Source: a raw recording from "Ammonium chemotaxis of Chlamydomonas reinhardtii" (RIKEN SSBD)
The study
A Petri dish assay of how the swimming green alga Chlamydomonas reinhardtii responds to ammonium. Wild-type strains, motility, phototaxis and ammonium-transport mutants and AGG1 transgenic lines were photographed over about 24 h.

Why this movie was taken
It is one of three similar recordings comparing the eyespot-less mutant eye3-2 (CC-4316, top row) with CC-124 (agg1-, bottom row). Left dishes are controls with two ammonium-free agarose blocks; right dishes have 21 mM NH4Cl in the top block and none in the bottom block. Strains and treatments are inferred from handwriting on the lids. By protocol, cells (10^6/ml) lie in about 2 mm of ammonium-free liquid under even white light, with blocks added at about the first photo. Green is the algae's own pigment and reflects local cell density, from movement or growth; single cells are not resolved. Colour photos from above; frames 1, 2, 4, 5 and 9 are at 0.0, 2.6, 10.1, 12.6 and 24.9 h, and black frames mean no photo. About 240 µm/pixel, estimated. Dishes were cropped, rescaled and tiled, so small shifts remain; exposure, tint and glare vary.

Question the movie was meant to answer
Does the distribution of green in each dish change over about a day, where relative to the blocks, and does it differ with strain or ammonium?

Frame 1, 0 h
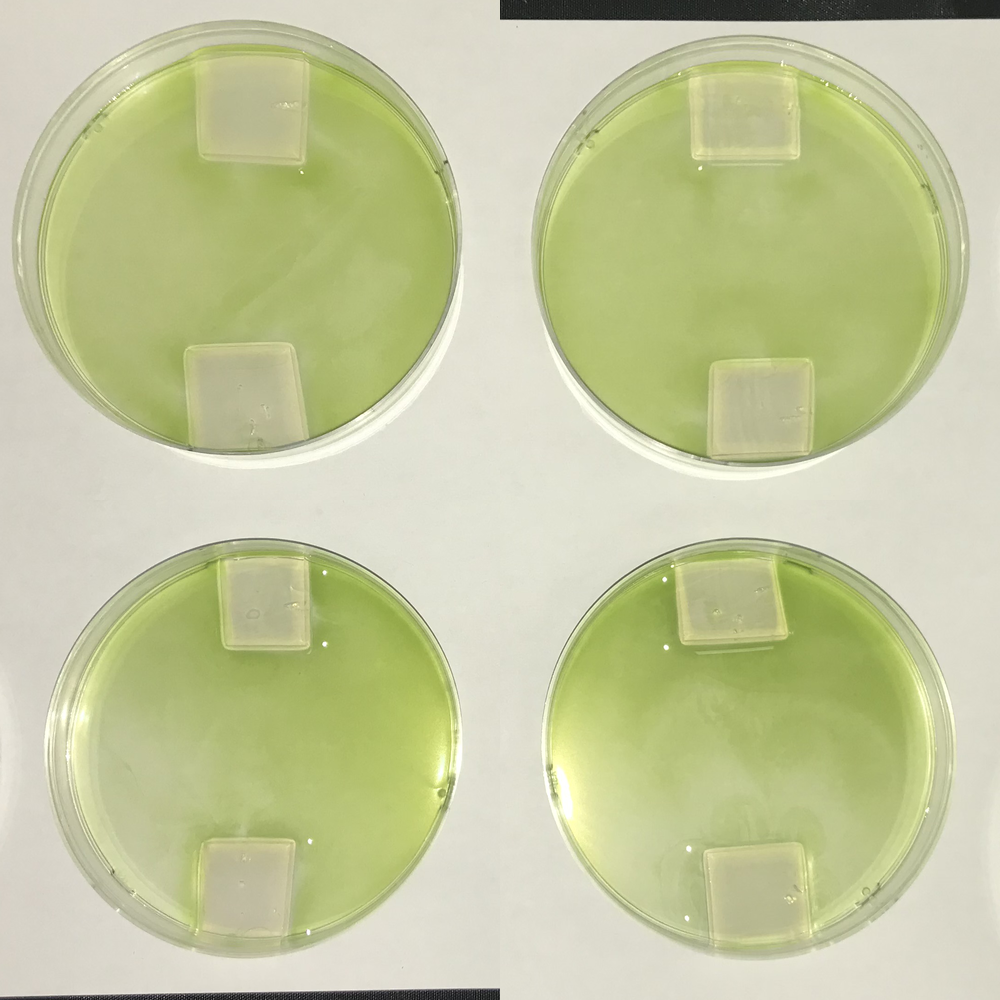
Each dish holds a suspension of *Chlamydomonas*, a single-celled alga that pulls itself through water with two beating flagella, so its chlorophyll maps where the population gathers. Cells normally steer by light: a carotenoid eyespot shades channelrhodopsins in the adjacent membrane, and the signal modulates as the cell rotates, biasing the two flagella. The eye3-2 cells (top) lack this pigment shield, so their light-directed steering should be impaired or altered; CC-124 (bottom) retains it, and other work reports that agg1- strains tend to swim away from light. The right-hand upper blocks will release ammonium, a preferred nitrogen source, testing whether a chemical gradient redistributes cells without normal eyespot-based steering.

At the start, no accumulation is specific to the ammonium block. The eye3-2 cells fill both dishes fairly evenly, with only faint cloudiness, and the agarose blocks are pale and essentially cell-free. The CC-124 cells are already uneven, thinner on the lower left and denser toward the upper or right side in both dishes, although glare exaggerates the pale side. Because the control shares this bias, and ammonium diffuses only millimetres in the first hour, phototaxis to slightly directional light or mixing during handling is the likelier cause. Later gathering must be judged against this unequal baseline.

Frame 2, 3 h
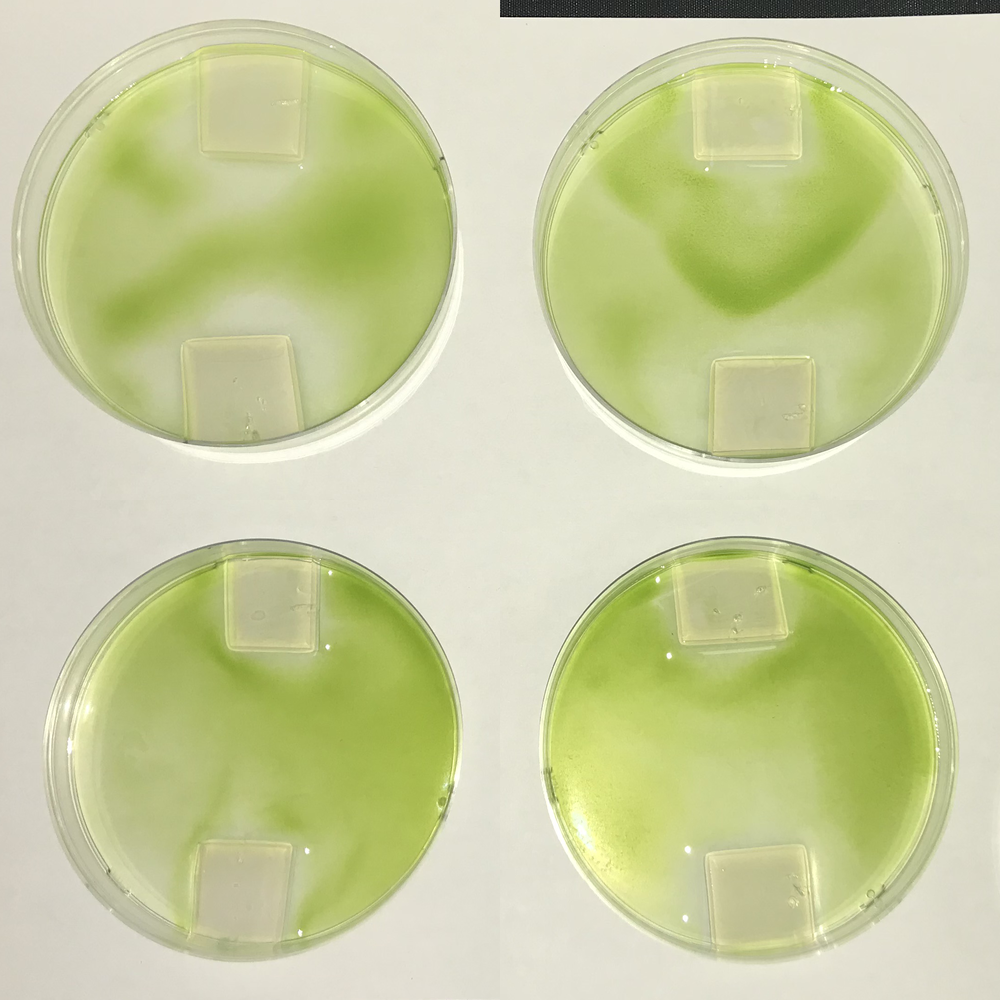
The cells have regrouped within 3 h, mainly by swimming or being carried by flow: this is early for growth, and total pigment per dish has stayed within about 10%, so growth cannot explain the bands alongside cleared areas. Pale halos now surround blank as well as ammonium blocks, so blocks themselves displace cells, perhaps through seeping fluid, another solute or local flow.

The ammonium-specific candidate is clearest in eye3-2. These cells form a dense, sharp-edged V bowing below the ammonium block, with moderate density inside it; control cells form a diffuse diagonal band between the blocks. Normal eyespot shading is therefore probably unnecessary for this response. The V's tip lies about 3.5 cm from the block, whereas diffusion alone should carry most ammonium roughly 1 cm, and only about a thousandth of the source strength to 2 cm. Convection probably spread it, or flow helped shape the band.

CC-124 cells show only a weak arc below the ammonium block and remain dense along the sides. Their control has a similar partial arc and keeps its right-sided bias, so attraction is not yet separable here.

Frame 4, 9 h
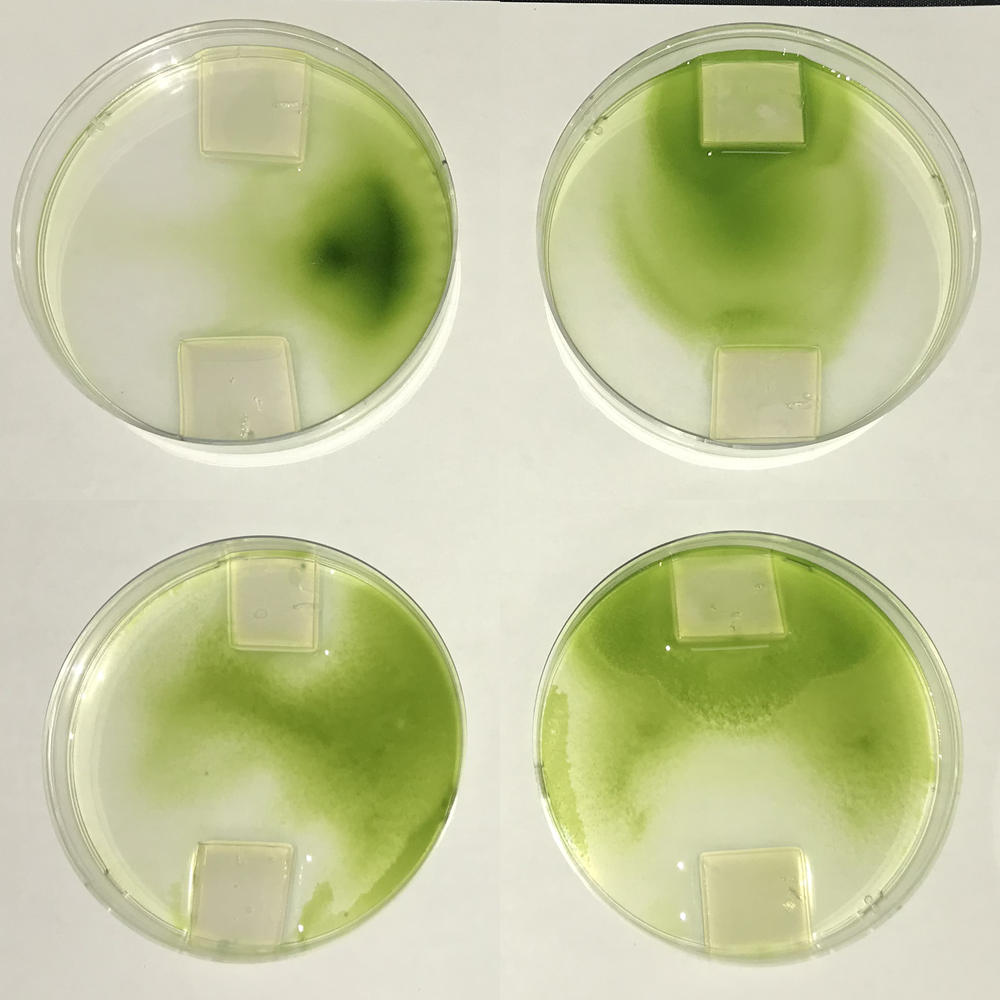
Cells of both strains now gather at the ammonium block, making attraction much more convincing. The pale halo there has filled: eye3-2 cells wrap the block densely as the earlier V gives way to a broad plume, and CC-124 cells form a dense, scalloped zone reaching about 2 cm below it. Both control upper blocks keep clear margins. The opposite flanks of the eye3-2 dish and the area above CC-124's blank block have emptied, so cells moved there; growth may add pigment but cannot explain clearing. Swimming cells probably bias their paths up a gradient that has had time to spread, without needing an intact eyespot.

Ammonium is not the only organizer. Control eye3-2 cells concentrate into an even darker patch beside one wall, perhaps through residual light steering or flow, and a fainter eye3-2 plume reaches the blank block. CC-124's grainy, sharp-edged patches near the walls suggest some cells have settled or stuck.

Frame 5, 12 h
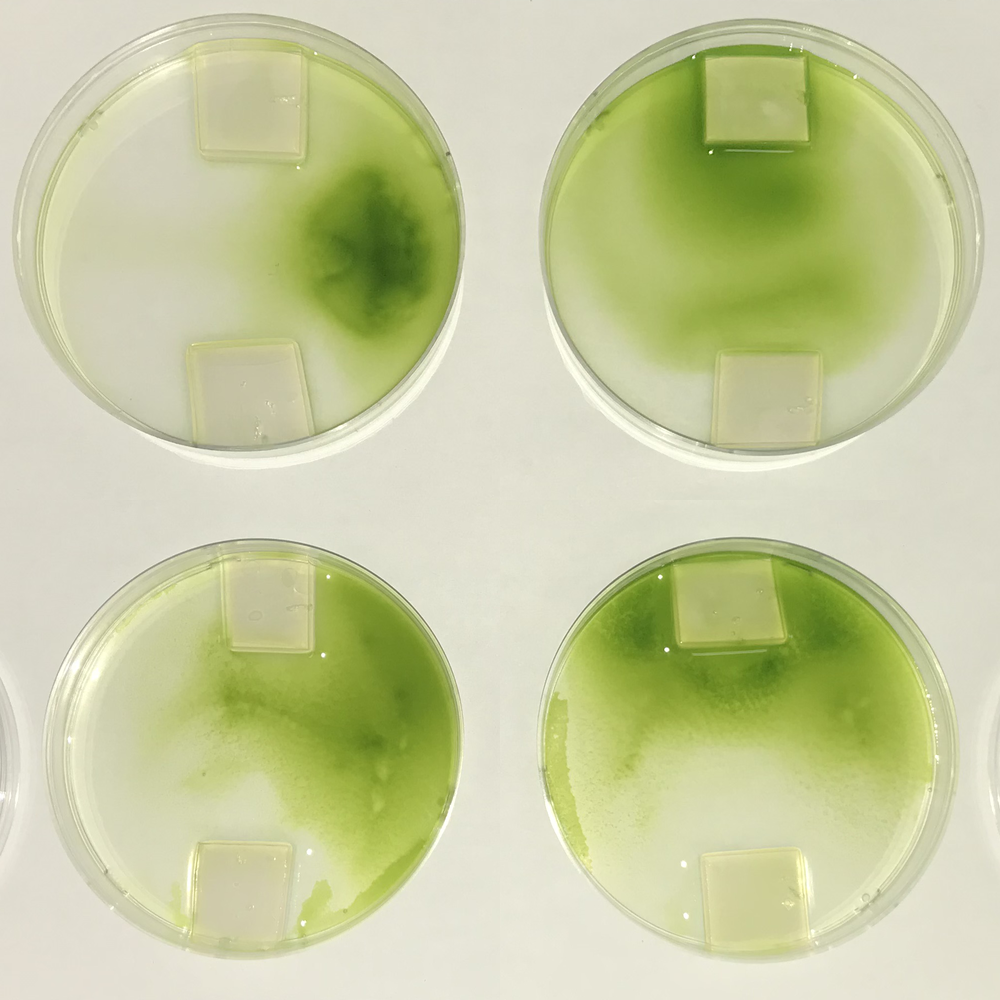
Attraction to ammonium persists in both strains, but its shape is changing. CC-124 cells concentrate into dark clumps beside and just below the ammonium block as the scalloped outer edge blurs and the lower flanks thin, so cells are probably still moving inward. The eye3-2 cells keep a dense core against the block, yet others spread back as a haze over the emptied flank and as a soft band near the blank block. A flattening gradient, through ammonium spread or uptake, could loosen their hold; slow flow is an alternative.

Controls show how strong the non-ammonium bias is. The eye3-2 patch stays by the wall but becomes rounder and lumpy, probably through bioconvection or settling. CC-124 shifts further toward the same side, filling the margin on that side of its upper block, so a clear margin there is not a lasting mark of lacking ammonium. A few pale spots now open within its dense side, where cells have locally thinned. CC-124's wall patches mostly keep their outlines, supporting attached cells, although the control's long wall band fades at the end farthest from the blank block.

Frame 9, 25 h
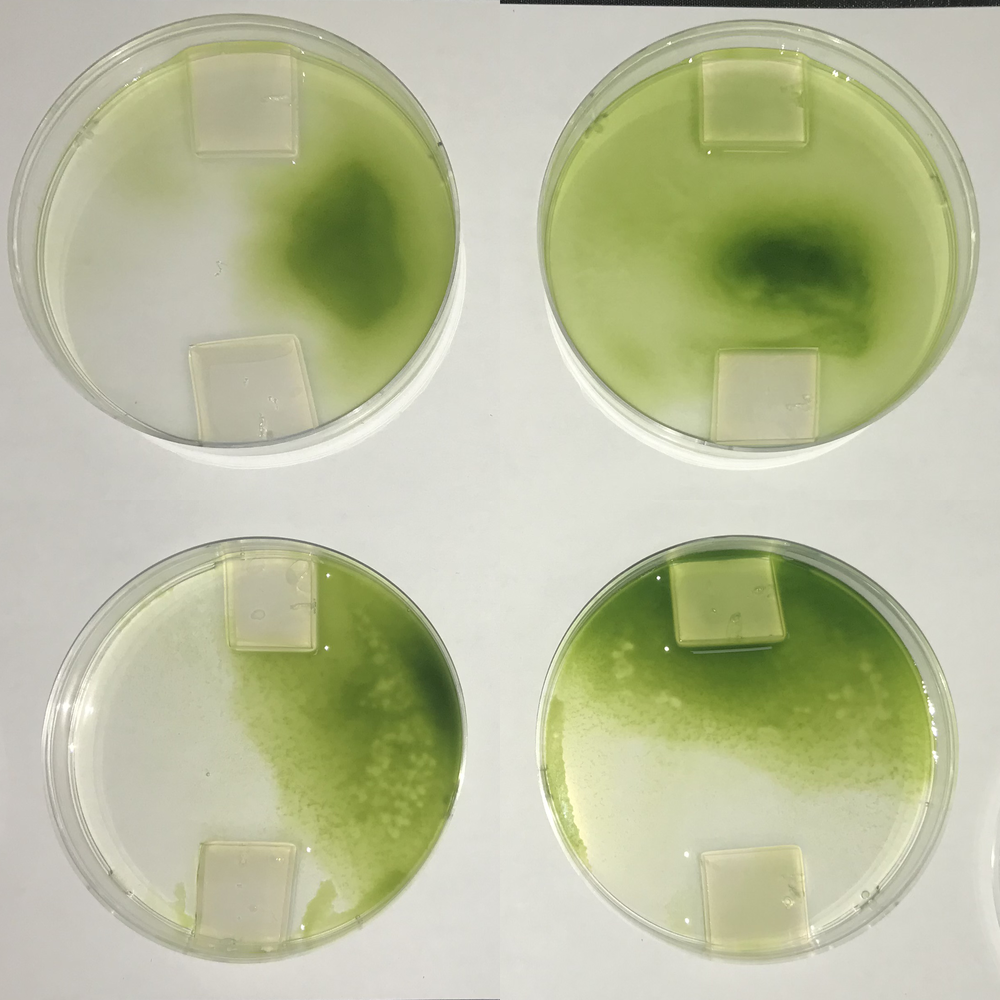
The strains now part ways: CC-124 cells still hold at the ammonium block, whereas eye3-2 cells have let go. CC-124 packs most densely around that block and empties the half near the blank one, while its control crowds the side wall. A shared light bias alone therefore does not explain the gathering at ammonium.

The eye3-2 cells have lost their core at the block. They form a compact, streaky patch nearer the blank block, within a haze that refills the cleared flanks. Pigment has risen as well as moved: the eye3-2 ammonium dish, level with its control at the start, now absorbs about 1.4 times as much, so ammonium has probably fed growth or greening; the CC-124 difference is smaller and uncertain. Probably ammonium has spread or been taken up until its gradient no longer guides eye3-2 cells, letting self-gathering by bioconvection or flow dominate; their control patch likewise persists, smoother. Whether the missing eyespot or another strain difference causes this release is unclear.

Pale spots, few at 12 h, now stud both CC-124 populations, so they do not require ammonium; they may be local clearings in settled cells.

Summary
*Chlamydomonas* cells redistribute by flagellar swimming, which light, chemicals and flow can bias. At 0 h, eye3-2 cells were nearly even, whereas CC-124 cells were already uneven. By 3 h the cells had regrouped around pale halos at all blocks, and eye3-2 cells formed a sharp V below the ammonium block. By 10 h both strains packed around ammonium while the opposite regions emptied, so cells moved there. Probably they swam up an ammonium gradient, with flow shaping the pattern. The eye3-2 control instead condensed beside one wall.

Near 12.6 h, eye3-2 cells kept a core at ammonium but spread back as haze, while CC-124 cells thinned along the lower flanks. By 25 h, CC-124 cells still crowded ammonium, and their control crowded a side wall. The eye3-2 cells had left ammonium for a compact patch between the blocks. Gradient loss and flow are possible reasons. Their dish also absorbed about 1.4 times as much as its control, after starting level, so growth or greening probably followed; it cannot explain the earlier clearing.

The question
Yes: the distribution changes in every dish, and it differs with ammonium and strain. Both strains gather around the ammonium block at about 10 and 12.6 h, unlike their controls. CC-124 still does so at 25 h; eye3-2 does not. The 3 h frame shows the first eye3-2 difference, but CC-124 remains ambiguous there.

The two similar recordings agree: eye3-2 fronts below ammonium at 2-3 h, cells filling to the block by 5 h, an off-block patch by 11-12 h, and CC-124 still at ammonium near 24 h. The answer is clear for redistribution and partial for cause. The missing eyespot does not prevent temporary gathering. The later release cannot be assigned to it, because the strains may differ in other genes. Strong control drift, missing time points and inferred labels also limit it.

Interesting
1. Both controls drift toward the same side from 10 h, and do so in all three recordings. CC-124 tends to swim away from light [PMC8309459], and eyeless mutants can reverse phototactic direction [PMC7619489]. If the eye3-2 parent swims toward light, reversal could send both strains the same way; shared flow or a thermal bias could too. The drift is well supported, its cause is not. Rotate dishes, repeat in darkness, and include nonswimming cells.

2. The eye3-2 cells form a sharp V about 3.5 cm from ammonium at 3 h, farther than diffusion should reach. In the other recordings a sharp edge 3.6-4.2 cm out encloses cells filling to the block by 5 h, so the V is probably the rim of a collecting zone set by convected ammonium; brief early avoidance of high ammonium remains possible. Map ammonium with dye-tracked flow, vary its dose, and use gelled or thinner liquid.

3. CC-124 wall patches mostly keep their outlines from 10 to 25 h, and pale spots, first seen in the control at 12.6 h, stud both populations at 25 h; eye3-2 shows neither clearly here. The spots recur in the other CC-124 dishes, but lasting wall patches do not, and late eye3-2 patches there contain larger pale holes. Attachment is therefore a moderate guess, not an established strain trait, and the spots' origin is unknown. Rinse dishes gently, image the spots microscopically, and test adhesion-deficient cells.

